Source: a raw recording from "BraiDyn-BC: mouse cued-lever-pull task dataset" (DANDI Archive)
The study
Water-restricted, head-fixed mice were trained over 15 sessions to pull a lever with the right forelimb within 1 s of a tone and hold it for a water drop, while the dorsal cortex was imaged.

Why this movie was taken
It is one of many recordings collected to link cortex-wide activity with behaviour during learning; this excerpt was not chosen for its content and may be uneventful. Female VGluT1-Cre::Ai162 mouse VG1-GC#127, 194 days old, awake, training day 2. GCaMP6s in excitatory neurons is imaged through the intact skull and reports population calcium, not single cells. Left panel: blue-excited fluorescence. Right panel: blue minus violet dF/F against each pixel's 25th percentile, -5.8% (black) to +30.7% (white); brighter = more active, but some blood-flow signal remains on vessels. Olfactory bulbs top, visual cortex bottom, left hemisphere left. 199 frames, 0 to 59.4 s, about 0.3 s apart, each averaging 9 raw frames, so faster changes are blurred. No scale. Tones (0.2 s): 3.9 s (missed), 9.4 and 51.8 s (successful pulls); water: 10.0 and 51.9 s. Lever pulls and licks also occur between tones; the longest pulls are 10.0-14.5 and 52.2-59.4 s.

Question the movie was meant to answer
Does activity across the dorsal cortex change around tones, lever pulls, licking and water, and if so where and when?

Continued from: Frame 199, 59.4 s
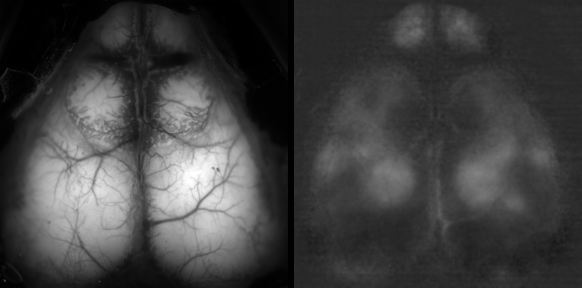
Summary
Excitatory neurons across the dorsal cortex share input through the thalamus, callosum and long-range axons, so activity is usually mirrored between hemispheres. In this mouse it came in recurring bouts lasting a few seconds, most without tone or water but nearly all with self-initiated licks and lever pulls. Many began broadly or frontolaterally and narrowed to paired, probably limb or trunk somatosensory patches (6.0-6.9, 19.2-21.6, 27.9-28.8, 47.4-48.6 s). After release, some passed to probable barrel and frontal motor cortex (7.5, 16.2, 25.2, 49.5 s). During still pauses before pulls, medial frontal and retrosplenial cortex were active while somatosensory cortex was low (26.4, 34.8, and most clearly 39.0 s).

The patches followed the recorded body movement closely, and held through the second long pull to 59.4 s. Frontolateral cortex followed licking better than pulling, imperfectly. Steep, near-cortex-wide surges occurred at 9.0-9.3 and 51.6 s. The sinus signal brightened within about 0.3-0.6 s of movement onset and often faded while cortex stayed active, so it is mainly vascular; blood signal may also have deepened some troughs.

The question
Yes for movement, partly for the task. Around the successful trials, frontal then posterior cortex surges at 9.0-9.3 s and almost the whole dorsal cortex at 51.6 s; then orofacial and limb or trunk cortex dominate during water, licking and holding (10.5-12.3, 52.5-59.4 s) while probable barrel cortex falls. Self-initiated bouts without tone or water give the same limb and orofacial pattern, mostly rising within about 0.3 s of the first lick or pull. A pull without recorded licks (41.3-42.2 s) activated the patches but not frontolateral cortex. The missed tone at 3.9 s brought no activation; broad activity returned with licking at 5.0 s.

The tone's own effect is unresolved. The first surge began before its tone, and the tone, a pull and a lick share the frame of the second. In two later sessions of this mouse, tones had no surge in the same frame, yet surges appeared away from tones; in another mouse that neither licked nor pulled, 11 missed tones gave no consistent step. Water cannot be separated from licking and holding.

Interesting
1. Limb or trunk patches outlast frontolateral cortex and scale with body movement (r = 0.87 over thirty 2 s periods; 0.75 and 0.57 in two later sessions of this mouse). Postural and limb feedback is the likely reason. Confidence in the link is high, in feedback rather than motor command moderate. Body video, and mapping the patches by limb and trunk stimulation, would test it.

2. The olfactory bulbs peak on average about 1.5 s after movement onset, here and in two later sessions, and can outlast cortex (25.5, 49.2 s), but once rose before a pull (31.8 s). Sniffing or arousal could drive them. Confidence in the timing is high and in the cause low. Recording respiration and pupil size, or briefly blocking a nostril, would help.

3. Cortex-wide activity rose before the 9.4 s tone, and no lick or pull had yet been recorded. Anticipation, a preparatory jaw or whisker movement, or a small clock offset could explain it. The brain did not shift measurably, and equally fast falls occur in other recordings, so an artefact is not required. Confidence in any link to the task is low. Checking clock alignment, comparing many tones with random times, and filming the face would separate these.

